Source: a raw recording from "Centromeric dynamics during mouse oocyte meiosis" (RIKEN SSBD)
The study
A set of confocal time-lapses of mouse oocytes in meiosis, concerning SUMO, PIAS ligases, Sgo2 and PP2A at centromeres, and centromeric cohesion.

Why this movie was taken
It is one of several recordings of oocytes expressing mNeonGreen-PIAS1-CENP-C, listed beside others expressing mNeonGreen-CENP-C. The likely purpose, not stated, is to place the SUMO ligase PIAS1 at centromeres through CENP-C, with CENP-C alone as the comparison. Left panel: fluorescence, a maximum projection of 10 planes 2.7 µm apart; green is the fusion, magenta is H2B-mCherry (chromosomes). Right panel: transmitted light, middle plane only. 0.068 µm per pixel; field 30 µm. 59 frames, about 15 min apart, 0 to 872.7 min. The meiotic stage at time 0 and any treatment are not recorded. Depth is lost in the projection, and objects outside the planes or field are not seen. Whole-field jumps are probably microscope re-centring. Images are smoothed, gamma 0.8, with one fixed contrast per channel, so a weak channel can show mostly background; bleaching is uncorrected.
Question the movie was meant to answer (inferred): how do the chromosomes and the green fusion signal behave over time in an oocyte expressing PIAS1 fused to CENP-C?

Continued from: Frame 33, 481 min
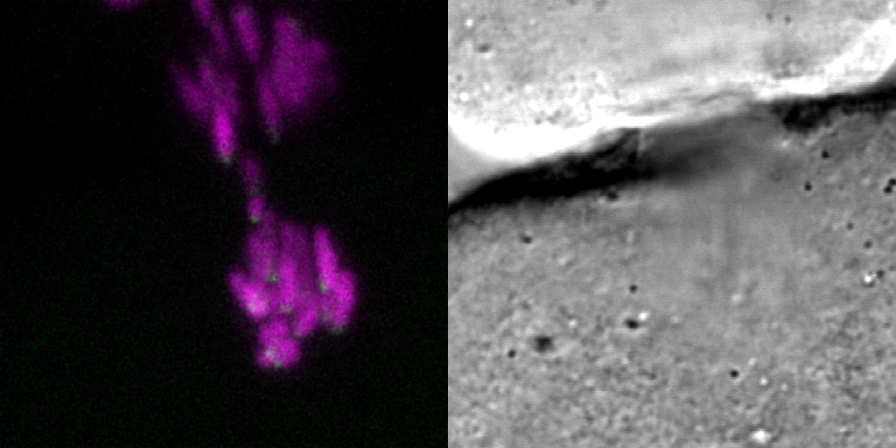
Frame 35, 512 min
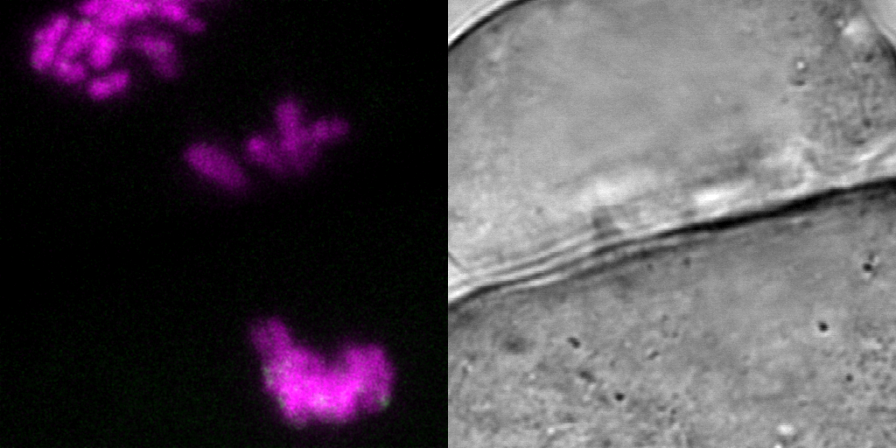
The oocyte has largely completed anaphase I and appears to be finishing polar body extrusion. Most separation was fast: by 497 min the chromosome sets were about 28 µm apart, twice the earlier distance, with little further parting afterward. A rounded compartment, roughly a field wide, now adjoins the oocyte across two closely apposed membranes. Cleavage looks complete in the middle plane, though a bridge elsewhere cannot be excluded. The darkened border at 481 min was therefore probably the forming cleavage cleft.

Delayed inner chromosomes at 497 min carry PIAS1-CENP-C at their pole-facing tips, and by 512 min they have joined a compact U-shaped mass, so their kinetochores were still being pulled. In the polar body, a separate group still trails near the cleft; fusion foci there are barely detectable, perhaps because of depth or dimming.

Many outer bodies are slim or short and separate, so single chromatids remain possible, but crowding and cropping prevent a count that would test sister cohesion.

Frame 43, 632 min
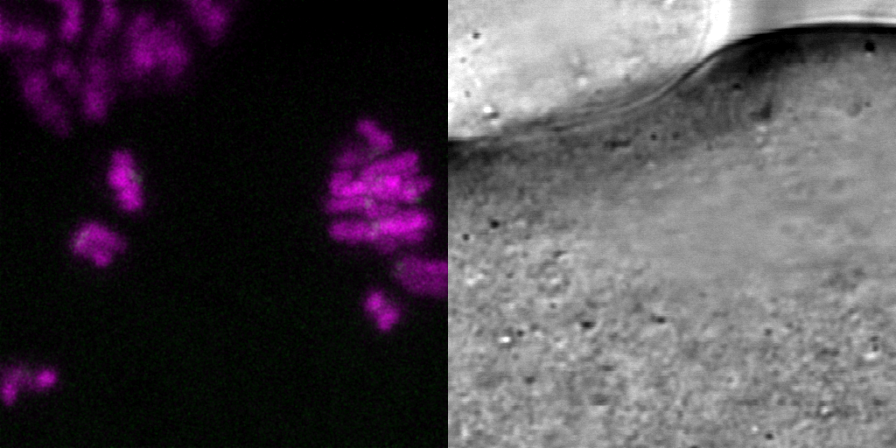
The oocyte has gone straight into meiosis II without rebuilding a nucleus: its compact mass loosens by 557 min, scatters as separate bodies by 572 min, and is largely gathered on a metaphase II-like plate by 617 min. At 632 min the plate holds parallel rods about 6 µm long, so a new bipolar spindle probably lies in the granule-poor cytoplasm, roughly parallel to the nearby cortex.

Several rods carry PIAS1-CENP-C near mid-length. Since mouse centromeres are terminal, these are probably sister chromatids joined at their centromeres with arms extended oppositely. Centromeric cohesion therefore seems to have survived anaphase I in at least these chromosomes, weakening my suggestion of widespread single chromatids.

At least four bodies remain off the plate at 632 min. One seen off the plate at 617 min was about 7 µm long with the fusion near its middle, so it too was probably a joined sister pair that had simply not congressed. Shorter ones may be single chromatids unable to bi-orient, or intact chromosomes seen obliquely or attached to one pole.

In the polar body, the trailing chromosomes draw close to the main set, which stays loose, without visible fusion foci.

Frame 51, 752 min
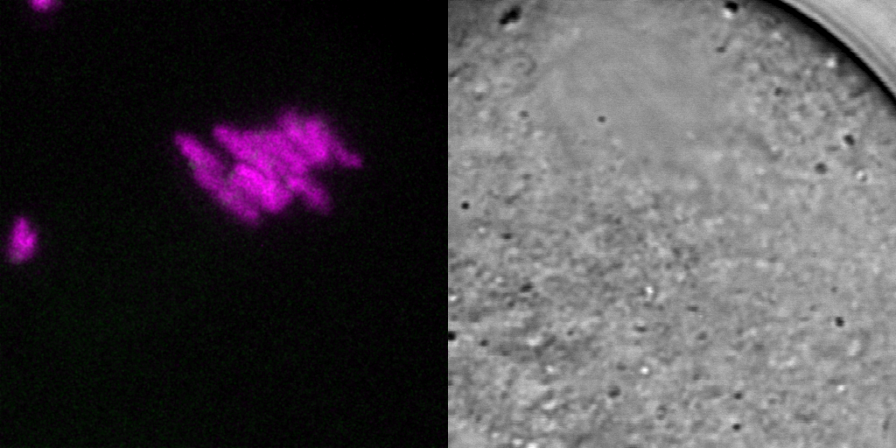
The oocyte is holding in metaphase II: its plate persists for the whole two hours with no split toward the poles. Mature mouse oocytes normally arrest here because Emi2 restrains the APC/C until fertilization, which probably applies here too. Parallel rods still about 6 µm long tighten into a denser plate by 737 min. They run roughly parallel to the cortex, about 10 µm away, beside granule-poor cytoplasm, so the spindle probably keeps that orientation. PIAS1-CENP-C stays faintly visible near mid-rod to about 707 min, then nearly disappears. CENP-C alone was still visible at centromeres at comparable times in two oocytes filmed that day, so bleaching alone is an unlikely explanation unless they were imaged more gently.

Alignment remains incomplete. Several strays at 647 to 677 min are bent or two-lobed and about 5 µm long, one with fusion where the lobes meet, as expected for joined sister chromatids; others are compact, about 2.5–3 µm. At 752 min two bodies lie about 17–19 µm from the plate centre, roughly beyond one spindle pole. One is about 3 µm long, which fits a single chromatid but equally a tilted sister pair, so loss of centromeric cohesion is possible but not shown. The field shifted and the polar body left view, so missing strays need not have joined the plate.

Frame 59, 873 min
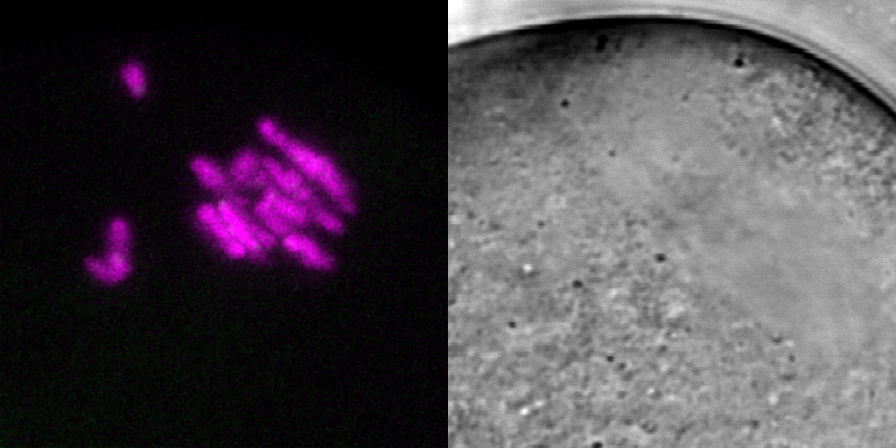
The oocyte still holds in metaphase II, with no anaphase split over the two hours, as expected if the APC/C stays restrained. The spindle keeps most rods parallel along its granule-poor region, but their order fluctuates: a gap opens by 767 min with one rod about 7 µm off the plate centre, a neat row returns by 797 min with that rod no longer apart, and the rods are staggered again by 873 min, when several measure only 3–4 µm. These could be single chromatids or tilted chromosomes.

Two strays are present at both ends of the interval, but only one can be followed. It stays short, about 2–3 µm, and comes from about 20 µm at 797 min to 12.5 µm from the plate centre, so it is the better candidate for a single chromatid. The other is two-lobed and 4.3 µm long at 767 min, more like a joined sister pair. It nears to about 10 µm at 782 min and is not seen apart at 797 min. A body at the field edge about 20 µm away from 813 min may be the same stray or another one. By 873 min an L-shaped body, about 5 µm long, lies 11.5 µm from the plate.

PIAS1-CENP-C is almost undetectable, so its late centromeric behaviour cannot be followed. Overall, homologues separated and much centromeric cohesion probably survived; local cohesion loss remains possible, but this movie cannot attribute it to PIAS1.

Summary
A mouse oocyte uses a spindle to pull homologous chromosomes apart while sister centromeres stay joined until meiosis II. At 0 min this oocyte was in prophase arrest, with PIAS1-CENP-C in about nine or ten foci and a weaker layer over chromatin. Loss of the nucleolus and nuclear haze placed envelope breakdown at about 45–60 min, and compact bivalents had formed by 105 min. From about 181 min many bivalents were stretched between opposite centromeres, implying bipolar pull resisted by chiasmata. Side-by-side rows formed and broke repeatedly (226, 256, 286, 376 min), with some bivalents remaining outside them; the farthest drew in only after 361 min. At 436 min the bivalents were probably a loose plate seen face-on. Anaphase I had very probably begun by 466 min and was clear at 481 min; by 512 min a polar body appeared cut off in the middle plane. No nucleus re-formed. The retained chromosomes scattered by 572 min, were largely on a plate by 617 min and stayed in apparent metaphase II arrest until 873 min, with strays still off the plate.

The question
The movie answers this partly. PIAS1-CENP-C marks centromeres from clustered prophase foci (0 min) through meiosis I (271 and 391 min) into anaphase (466 and 481 min). It also coats the arms early: this layer is strong to about 135 min, about a third of that by 271 min and faint by 361 min, while H2B does not fall. CENP-C alone shows it too, so it is not PIAS1-specific. The foci fade to near background by 873 min. In two CENP-C oocytes filmed the same day they fade much less, so bleaching alone is unlikely to explain the loss if imaging was equal. Anaphase I begins about 7 hours after envelope breakdown, so the fusion did not block meiosis I. One CENP-C oocyte entered anaphase at about 6 hours, a second PIAS1-CENP-C oocyte at about 6.5 hours, and the other CENP-C oocyte stayed in metaphase I throughout. Rods with mid-length foci at 632 min suggest that much centromeric cohesion survived. Whether PIAS1 changed alignment, SUMOylation or cohesion needs more oocytes, a SUMO readout and complete sister counts.

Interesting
First, bivalents gain and lose side-by-side order for hours, and the face-on array at 436 min is about 23 µm wide, against about 17 µm in a CENP-C oocyte. Both CENP-C oocytes had a stretched row within about 4 to 5 hours of envelope breakdown. A second PIAS1-CENP-C oocyte was more compact, so this may be variation between oocytes. Confidence is moderate for the looseness, low for its cause. Spindle labelling, cold-stable microtubules and Mad2 staining across more oocytes would help.

Second, bodies stay off the metaphase II plate. Some are two-lobed and about 4–5 µm long, like joined sisters; one stays only about 2–3 µm long from 797 min and could be a prematurely separated chromatid, though tilt or a mono-attached intact chromosome also fits. The strays are clear; their identity is uncertain. Chromosome spreads with centromere counts, and Sgo2, PP2A and Rec8 staining, would test it.

Third, a few chromosomes lag in anaphase: at 481 min two outer ones carry centromeres facing inward, probably late members of the inner set, and a group still trails near the cleft at 512 min. Merotelic attachment or delayed release is possible; confidence is low. Faster full-volume imaging with labelled microtubules would distinguish these.

